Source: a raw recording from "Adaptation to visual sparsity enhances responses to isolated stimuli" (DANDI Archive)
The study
The authors image genetically targeted motion-vision neurons in the optic lobe of living, head-fixed fruit flies by two-photon microscopy while the fly views light and dark patterns. They ask whether and how responses depend on stimulus sparsity, that is, whether contrast changes are rare and isolated or dense.

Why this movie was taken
It is one of many recordings across cell types and flies; nobody chose it for what it shows, so it may be uneventful. L1 lamina neurons, an input to the ON (brightening) pathway, express GCaMP6f (brighter = more calcium) in a female Drosophila, 2-7 days old (listed genotype +;UASGC6f_L1(5a);+). One optical plane, 930 nm excitation. Top: fluorescence. Bottom: difference from each pixel's clip median (grey none, white brighter, black dimmer). This is the first minute of 15 min: 195 frames, each averaging 4 raw frames, about 0.31 s apart at the stated 13 frames/s (the file also lists 3), so faster changes are blurred. Background was subtracted and the images smoothed; no motion or bleaching correction was added to the authors' alignment. Paired black and white edges may be tissue motion; faint stripes may be stray stimulus light. Stimulus identity and times, and scale, are not recorded.

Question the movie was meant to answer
Does calcium in L1 neurons change during visual stimulation, and if so where, when and in which direction?

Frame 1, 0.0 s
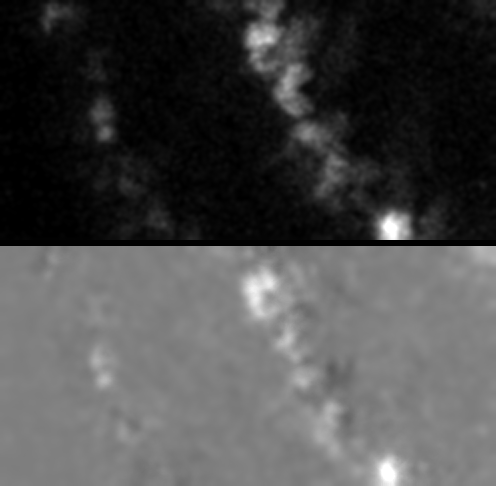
L1 neurons are lamina monopolar cells, one per visual column, so their array maps the visual field. Other work shows that photoreceptors R1-R6 release histamine onto them in light, opening chloride channels. L1 therefore hyperpolarizes and its calcium falls at brightening, whereas dimming depolarizes it and raises calcium. Its axon makes synaptic arbors in medulla layers M1 and M5, and its glutamate inhibits Mi1 and Tm3 targets, inverting the sign to build the ON pathway. The experiment asks whether this calcium signal follows contrast changes, and ultimately whether their sparsity matters.

Here GCaMP6f labels a strong chain of lumpy swellings and a fainter, roughly parallel row, probably terminals of neighbouring columns in the two medulla layers, though which layer is which cannot be told. Baseline differs widely between terminals, and one at the end of the main chain is much the brightest, from calcium, expression or focal depth.

Several terminals in both rows start above their clip median, which could mean elevated calcium. But darker patches flank the main chain on one side, so a small tissue displacement probably contributes, and early bleaching could too. One frame cannot establish a visual response.

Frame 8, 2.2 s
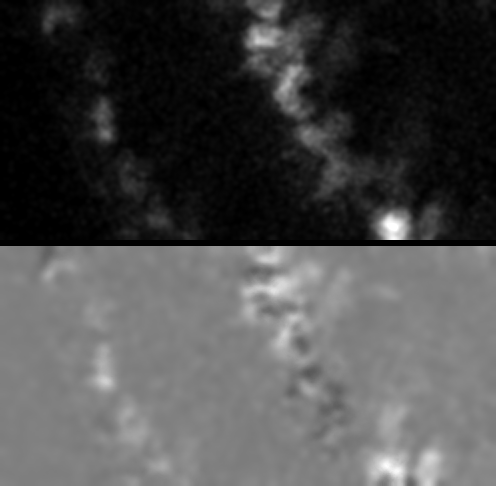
The fainter parallel row of L1 terminals brightens over the first 2 s while the brain shifts under the focal plane, so calcium and position change together. The row climbs from about 15% to 32% above its median, with little paired loss. A calcium rise from depolarized cells is possible, but photon noise outside the cells, which would carry stray screen light, stays low and steady, so nothing here marks a visual event. Adjustment to the start of scanning, or a change in depth, could do the same.

The main chain does not rise with it. For the first 0.6 s it stays mostly above its median, strongest in the large terminal near its upper end. By 1.2 s, closely paired gains and losses cross individual terminals, as expected if they are displaced toward the brightest terminal's end. At 2.2 s the lower main chain sits slightly below median while faint profiles beside it and next to the brightest terminal become clearer, suggesting some movement in depth, perhaps from muscle contraction or hemolymph pumping. If the rows are M1 and M5 arbors of the same columns, a shared voltage change should probably move both alike, so a visual response is not yet established.

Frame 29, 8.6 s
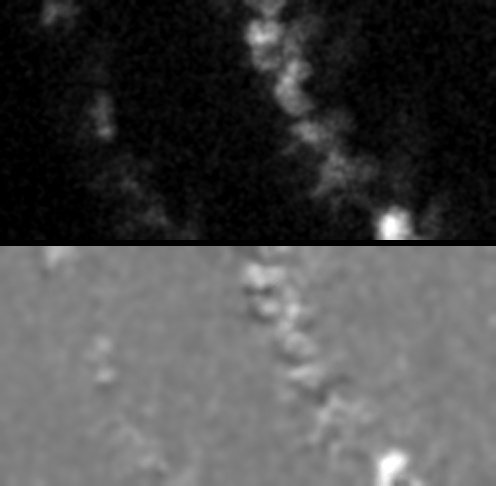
The parallel row of L1 terminals now gives calcium changes that movement does not explain: it darkens and brightens in step with what is probably the stimulus. Photon noise outside the cells, which stray screen light raises, goes up at 4.0–4.9, 6.2–7.1 and from 8.3 s, and falls between, as if the screen flashed about every 2 s. The row drops from 36% to 14% above its median at 4.3 s, jumps to 56% above at 5.2 s when the noise falls, sinks again by 6.2 s, rebounds to 42% above at 7.4 s and is near median at 8.3 s. Light-driven hyperpolarization, then depolarization at dimming, would produce this. Within each bright phase the row partly recovers, a transient that suits a cell signalling contrast.

The main chain does not share these swings and mostly reports position. From 3.1 to 4.3 s, gains and losses sharpen side by side within single terminals, give way to weak gains at 5.5 s, return in nearly the same places at 6.5 s and fade by 7.4 s, so the brain moves between a few positions, probably driven by muscle or hemolymph pumping. The brightest terminal's gain also persists, which slow calcium decline, later bleaching or a position offset could each explain.

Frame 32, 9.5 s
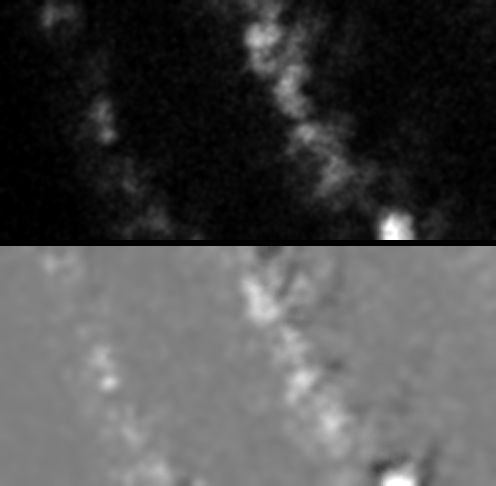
A brain jolt and a calcium rise in the parallel row follow each other here, and their order separates them. Between 8.9 and 9.2 s the losses on the main-chain terminals switch from one edge to the opposite one, most clearly on the brightest terminal, as the whole tissue moves toward that terminal's end of the chain, probably by muscle contraction. The parallel row is carried along but does not brighten: it stays about 15–19% above its median.

Only by 9.5 s, with the tissue already shifted, does the row rise to about 35% above median. Photon noise from the screen drops at the same moment, so the rise is probably dimming-driven depolarization of L1, as at 5.2 and 7.4 s.

The main chain's overall fluorescence changes by only about 1% between 9.2 and 9.5 s. Its broader gains by then, strongest in the lower chain, came in with the shift and are better explained by position or focus. If the rows are M1 and M5 arbors of the same columns, a strong change in one and almost none in the other is unexpected.

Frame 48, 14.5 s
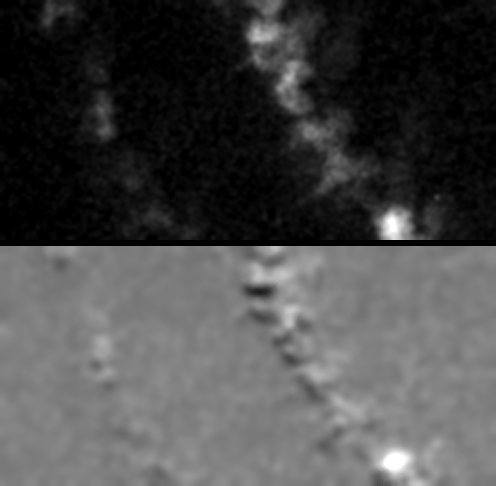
The parallel row of L1 terminals keeps following the screen through two more cycles while the tissue holds nearly still, which makes calcium the best explanation. It falls to its median by 10.5 s, recovers to about 22% above by 11.4–12.0 s, drops to 6% below at 12.6–12.9 s, returns to 36% above at 13.5 s and drops again at 14.5 s. Each fall comes as photon noise from stray screen light rises and each recovery as it falls, so L1 loses calcium in light and regains it in darkness. Other work finds this same polarity in L1, hyperpolarizing at light onset and depolarizing at light offset [PMC8967382].

The main chain holds about 10% above its median through both cycles with no matching change. Its broad gain is therefore mostly position or focus, in line with the displaced posture adopted at 9.2 s.

By 14.5 s the brain has shifted back: losses line the main-chain edges facing the brightest terminal's end and the broad gain is weaker. The row falls at that same moment, so movement could add to this one drop, but not to the two before it.

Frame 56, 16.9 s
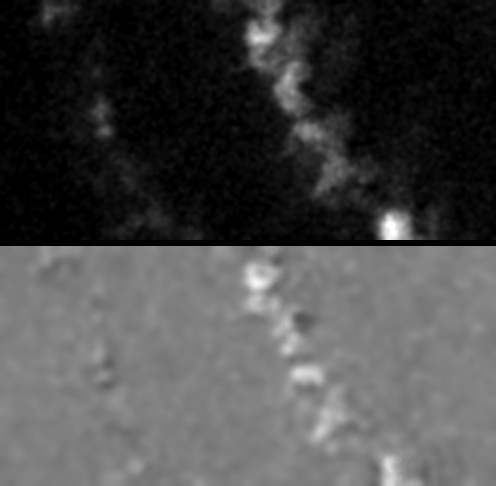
The parallel row of L1 terminals goes through another light–dark cycle. It sits about 10–15% above median while photon noise from the screen is high at 14.5–15.1 s, starts to recover as that noise fades at 15.4 s, peaks at 48% above at 15.7 s with little paired loss, and falls to 6% below by 16.6 s as the noise returns. Dimming-driven depolarization followed by light-driven hyperpolarization explains both the direction and the timing, and GCaMP6f is fast enough to follow it.

The main chain does not share that time course: it stays about 10% above its median and is, if anything, slightly higher at 16.9 s while the row is low. If the rows are M1 and M5 arbors of the same columns, they should change together, so they may serve different columns or handle calcium differently.

Tissue is still moving. At 16.0 s losses line the main chain's edges facing the parallel row, and by 16.9 s those edges have gained, a small sideways shift. The row's fall between 16.3 and 16.6 s comes with little displacement, so that movement does not account for it.

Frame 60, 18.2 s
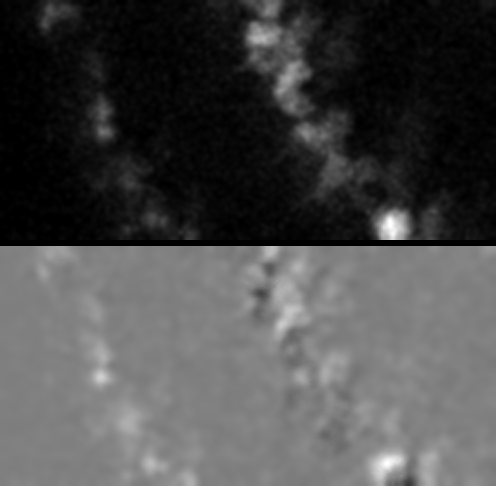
The parallel row of L1 terminals switches back to high calcium as the screen apparently goes dark again, about 2 s after the last peak. It is at its median while photon noise is high at 16.9–17.2 s, then rises along most of its length to 35% above at 17.5 s, exactly as the noise falls, and is still there at 18.2 s. Little paired loss accompanies the rise, so dimming-driven depolarization is the likeliest cause. This is the seventh such switch in a row, which makes a chance focus change unlikely.

The main chain again has no matching rise. At 17.8 s gains and losses sit side by side on its terminals, and by 18.2 s much of its earlier gain has gone while dim profiles next to it and beside the brightest terminal become clearer. That resembles 2.2 s and suggests movement sideways and in depth, so the chain's drop is probably displacement rather than brightening-driven hyperpolarization. The row stays raised through this movement.

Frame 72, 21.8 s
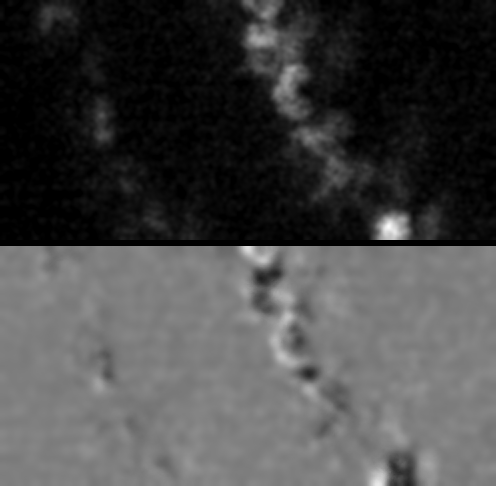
The parallel row of L1 terminals stays high through the longest dark period since the flashes began and sags slowly, then loses calcium when the screen apparently brightens. The row is about 34% above its median at 18.8 s, 22% at 20.0 s and 15% at 21.2 s, while photon noise stays low. A gradual sag in darkness fits other work, where L1 calcium shows a transient contrast component and a sustained one that depends on luminance [PMC8967382]. Slow settling in focus could add to it, and the main chain also drifts down slightly over these seconds.

At 21.5 s the noise steps up to a level between the earlier bright and dark phases, and the row falls to its median at once and 10% below by 21.8 s. The first part of that fall precedes the jump, so light-driven hyperpolarization is the better explanation.

By 21.8 s the tissue has jumped: main-chain terminals gain along edges facing the parallel row and lose in their interiors or opposite edges, and the brightest terminal splits likewise. That is displacement, probably muscle-driven, and part of the row's last dip may be too.

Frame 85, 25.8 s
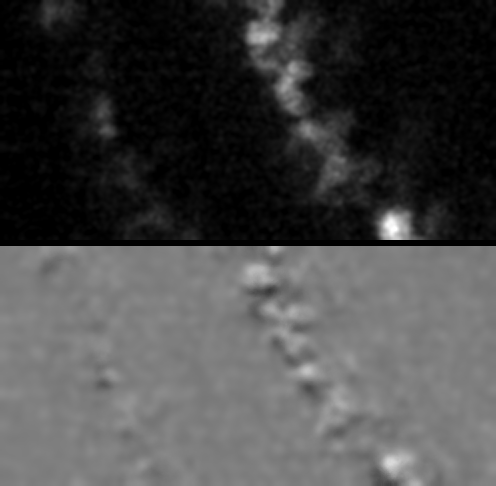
The parallel row of L1 terminals settles at a lower level under what is probably a steady, intermediate screen. After a brief partial rebound to 9% above median at 22.5 s, it stays about 3–11% below from 23.1 s on, against 15–35% above during the preceding darkness. Photon noise no longer alternates, and neither does the row, so its low calcium is consistent with L1 being held more hyperpolarized by constant light.

The brain meanwhile stays displaced for at least 1.3 s and then returns. At 22.5 and 23.1 s, main-chain terminals lose on edges away from the brightest terminal's end and gain on edges toward it, so the shift runs along the chain as well as sideways. The lower chain and brightest terminal dim while faint profiles beside them become clearer, suggesting a recurring movement that includes depth.

By 24.0 s the strong pairs have collapsed and the tissue has swung slightly past its usual position, away from the brightest terminal's end, where it mostly remains at 25.8 s. The lower chain and brightest terminal rise with this swing, but the parallel row does not, so their rise is probably focus rather than depolarization.

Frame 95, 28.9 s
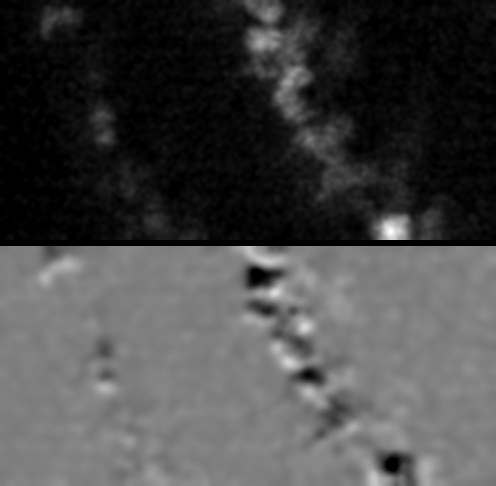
The parallel row of L1 terminals brightens twice in quick succession, and each time the rise passes along the row, before the brain jumps again. At 27.1 s its middle terminal gains about 30%; by 27.4 s the terminals further toward the brightest terminal's end gain over 40%. All are back near median at 27.7 s. A second, weaker flicker starts in the middle terminal at 28.0 s, the far terminals join at 28.3 s, and it is over by 28.6 s. Neighbouring columns view neighbouring points, so a dark edge or object crossing the field could depolarize L1 in sequence like this. Overall screen light, judged by photon noise, does not step.

Tissue moves little along the chain meanwhile, so displacement is a poor explanation. The upper main chain and brightest terminal gain only slightly and with flanking losses, which may be focus.

A sideways shift at 26.5 s, with main-chain losses on edges facing the parallel row, had reversed by 26.8 s. By 28.9 s losses and gains pair along the chain's axis in both rows, showing the whole tissue displaced toward the brightest terminal's end, so that terminal's central loss is probably displacement or defocus.

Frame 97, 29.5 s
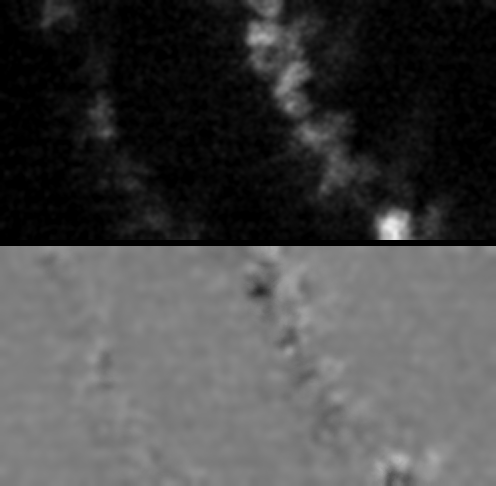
The tissue holds its displaced position for about another 0.3 s and then springs back, so the L1 terminals show no lasting calcium change from the jump. At 29.2 s the paired gains and losses along the main chain are almost unchanged, but by 29.5 s they have mostly collapsed and the parallel row is back near median. Such an abrupt release fits a brief muscle contraction better than calcium returning to baseline in many cells at once.

The brightest terminal's central loss weakens by 29.2 s, before the main chain moves back, so depth, tilt or a local calcium recovery may contribute. By 29.5 s it gains on the edge facing the main chain and loses on the opposite side, so most of its earlier loss was probably displacement. The main chain's faint remaining losses lie mainly toward the parallel row, with gains on the far side, suggesting a small sideways offset. Allowing for the shift, the parallel row stays within about 4% of its median throughout, unlike its rises at 27.4 and 28.0 s, so no response accompanies this jump.

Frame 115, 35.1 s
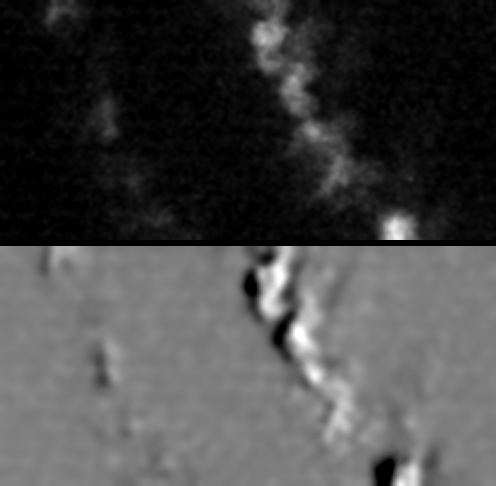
The parallel row of L1 terminals drifts slowly down while moving tissue carries both rows, ending in the largest sideways displacement so far. The row goes from near median at 29.5 s to about 10–17% below at 33.2–35.1 s, with no abrupt step and no step in photon noise from the screen. Slow adaptation to steady light, bleaching or a drift in depth could each do this. The main chain stays close to its median, so bleaching alone would have to affect the two rows differently.

At 30.5 s the main chain and brightest terminal gain on edges away from the brightest terminal's end; by 31.4 s the main-chain pairs reverse and the brightest terminal loses centrally, so the brain swings back along the chain. By 33.2 and 34.2 s the tissue is nearly at rest, main-chain changes are weak and patchy, and neither row shows a brief rise.

By 35.1 s both rows and the brightest terminal lose on edges facing the parallel row's side and gain opposite, so the tissue moves together, probably muscle-driven. The lower chain gains with little paired loss, while the faint profile beside the brightest terminal dims. A depth change is the likeliest cause because it arrives with the jump.

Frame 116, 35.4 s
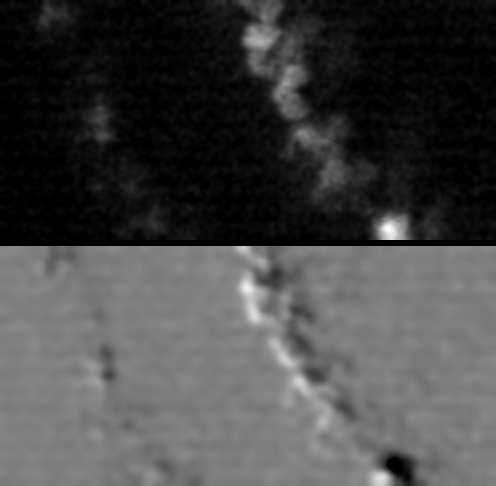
The brain swings back within about 0.3 s and overshoots its usual position, carrying both rows of L1 terminals toward the parallel row's side. The main chain's edge pattern inverts: edges facing the parallel row now gain and the far side loses. The brightest terminal and the parallel row's clearest profile flip the same way. Because all shift in one direction together, rigid tissue displacement explains this best, probably a muscle-driven jerk and rebound.

The lower chain's nearly unpaired gain at 35.1 s has become the same gain-and-loss pair, and the faint profile beside the brightest terminal is back near median. Both changes reverse with the swing, supporting position or depth over dimming-driven depolarization.

The parallel row still shows a net loss, about 14% below its median, but it was already that low before the jerk and the swing barely alters it. Its dimming therefore continues the slow drift of the preceding seconds rather than marking a new hyperpolarization.

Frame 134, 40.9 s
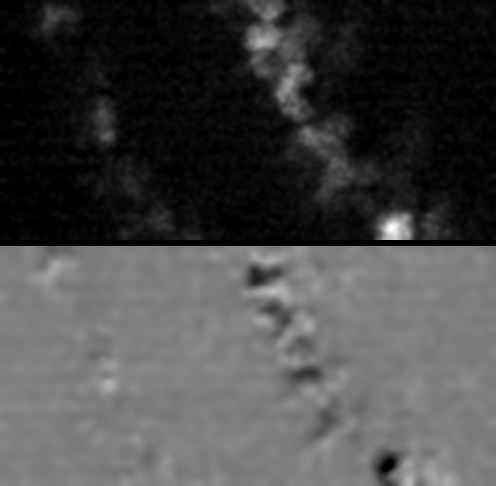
The parallel row of L1 terminals stays dim and then gives one sharp calcium transient at 40.0 s, its clearest since 27.4 s. From 36.3 to 39.4 s the row sits about 15–25% below its median, continuing the decline that began before the jerk; steady light, bleaching or a lasting change in depth could hold it there. At 39.7 s the terminals nearest the brightest terminal's end rise first, and at 40.0 s the middle of the row joins in, taking the row to 26% above median. By 40.3 s it is back to 11% below.

Dimming-driven depolarization of successive columns, as a dark edge or object crosses their field, would fit. Displacement does not fit well, because the tissue sat equally far toward the parallel row at 39.4 s while the row was at its dimmest. The main chain shows no net rise, and the brightest terminal, which kept a central loss through 39.1 s, returns only to about its median.

By 40.9 s the row makes a smaller, patchier rise. Main-chain terminals then lose on edges away from the brightest terminal's end and gain on edges toward it, as at 22.5 s, so this one may be movement.

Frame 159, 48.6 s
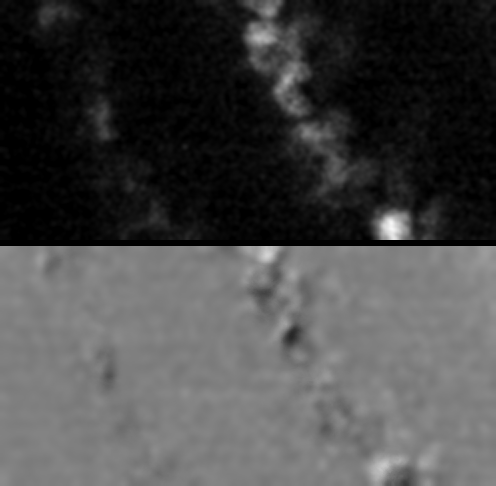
The parallel row of L1 terminals stays quiet for seconds and then fires another brief calcium transient that runs along it. From 43.4 to 47.7 s the row sits about 11–18% below its median with no rise. At 48.0 s its terminals toward the brightest terminal's end brighten by about 70%; at 48.3 s they are already dim again and the middle terminal peaks, taking the row to 31% above median; by 48.6 s all are back. The first terminals rise while the brain is still held in its displaced position, so movement does not cause it. Successive columns depolarizing as something dark crosses their field would, and the order matches that at 39.7–40.0 s.

The main chain shows no such transient. Its edge pairs are nearly gone at 42.2 s, return at 43.4 s and are weak again at 44.9 and 46.2 s. At 47.4 s a stronger jump, probably muscle-driven, carries the tissue toward the brightest terminal's end and toward the parallel row's side, and it is held until 48.0 s. The brightest terminal's central loss deepens with both displacements and eases between them, so it mainly tracks position. By 48.6 s the tissue is mostly back, and one mid-chain terminal's small loss is probably residual displacement.

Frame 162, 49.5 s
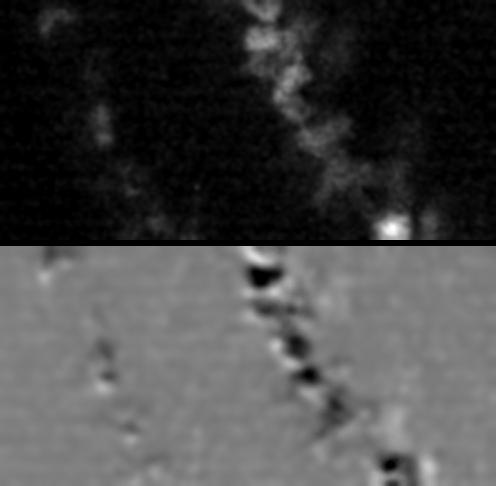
The brain settles for about half a second and then jerks again, carrying both rows of L1 terminals toward the brightest terminal's end and slightly toward the parallel row's side. At 48.9 and 49.2 s the main chain is close to median, with only faint edge pairs. The mid-chain loss seen at 48.6 s has gone by 48.9 s, which fits residual displacement, although a brief local calcium fall is not excluded.

Within 0.3 s, by 49.5 s, main-chain terminals lose strongly on edges away from the brightest terminal and gain on edges toward it. The parallel row pairs the same way, so the tissue moves as one, probably pulled by muscle. Losses outweigh gains in the main chain and brightest terminal, as brightening-driven hyperpolarization could produce. However, faint profiles beside the brightest terminal become clearer, as at 22.5 and 40.9 s, so this recurring movement probably includes depth. The parallel row, which answered the earlier light changes most clearly, keeps the same net level across the jerk, so the chain's dimming is unlikely to be a visual response.

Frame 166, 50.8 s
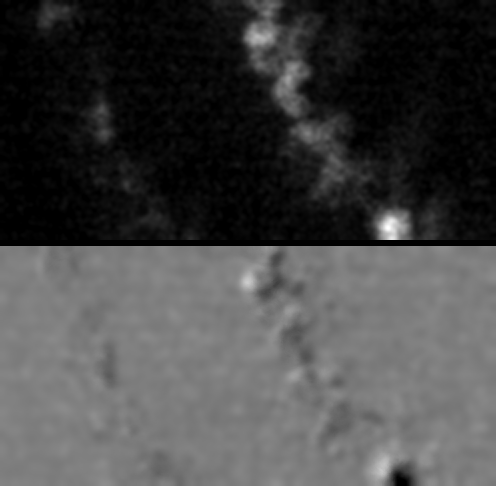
The brain reaches the peak of its jerk at 49.8 s and then relaxes over roughly 0.6 s, carrying the L1 terminals back close to their usual position. At 49.8 s the main chain's gain-and-loss pairs are slightly stronger than at 49.5 s, and the brightest terminal's central loss deepens with them. The pairs weaken by 50.2 s and nearly vanish by 50.5 s. Since the brightest terminal recovers on the same schedule, most of its loss was probably displacement or defocus. This return looks more gradual than the release at 29.5 s, as if muscle tension eased off.

A faint net dimming remains in both rows at 50.5 and 50.8 s, about 3–5% in the main chain and 14% in the parallel row. Both were at much the same levels in the quiet moments of the preceding seconds, so this is their slowly reached low level under steady light rather than a new hyperpolarization; bleaching or depth may contribute. By 50.8 s the uppermost main-chain terminal gains toward the parallel row and the brightest terminal splits similarly, indicating a small new sideways shift.

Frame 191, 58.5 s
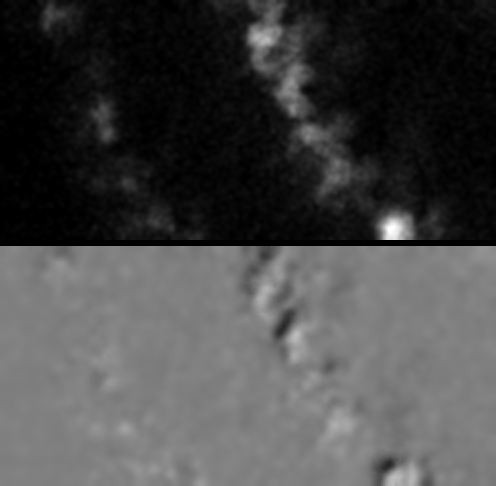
The parallel row of L1 terminals gives its strongest transient since the flashes, and again it travels. At 55.7 s the middle terminal jumps by about 60%, and at 56.0 s it is back near median while the terminals toward the brightest terminal's end gain about as much; by 56.3 s all are quiet. The tissue is nearly still throughout and the main chain's overall fluorescence changes by about 1%, so movement is a poor explanation. Columns depolarizing one after another as something dark crosses their field fits well. The order is the reverse of 48.0–48.3 s and matches 27.1–27.4 s, so the crossing direction probably differs.

By 58.2 s photon noise from the screen falls toward its earlier dark level, and the row rises from about 8% below median to 7–9% above, which it keeps at 58.5 s. Sustained dimming would depolarize L1 this way.

Movement continues around these events. Edge pairs flip between 50.8 and 52.0 s as the brain swings away from the parallel row, and a strong jump toward the brightest terminal's end at 52.3–52.6 s dims the main chain before it recovers by 52.9 s. The lower chain's modest gain from 56.0 s outlasts the row's transient and is probably tilt or depth.

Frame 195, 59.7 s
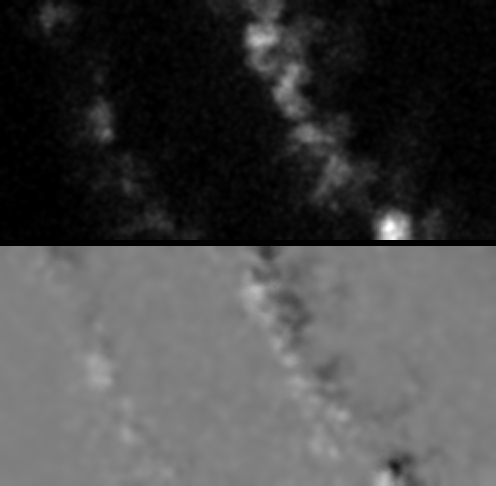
The parallel row of L1 terminals holds raised calcium for the last second while the screen is apparently dark. It stays about 6–12% above its median from 58.5 to 59.7 s, against 5–15% below for most of the previous half-minute, and photon noise stays at its low, dark-phase level. The gain is spread along the row with little paired loss. Maintained dimming-driven depolarization explains this better than focus, because it began with the fall in noise rather than with a jump. It is weaker than in the earlier darkness, perhaps from bleaching or adaptation.

The main chain shows no net rise and again mainly reports position. From 58.5 to 59.4 s, while the tissue is offset toward the brightest terminal's end, gains and losses alternate along the upper chain. By 59.7 s nearly the whole chain gains on edges facing the parallel row and loses opposite, and the brightest terminal's loss swings to the flank away from that row, as expected if the tissue slides sideways as one, probably pulled by muscle. The lower chain's gain breaks into patches at 58.8 s and only partly returns.

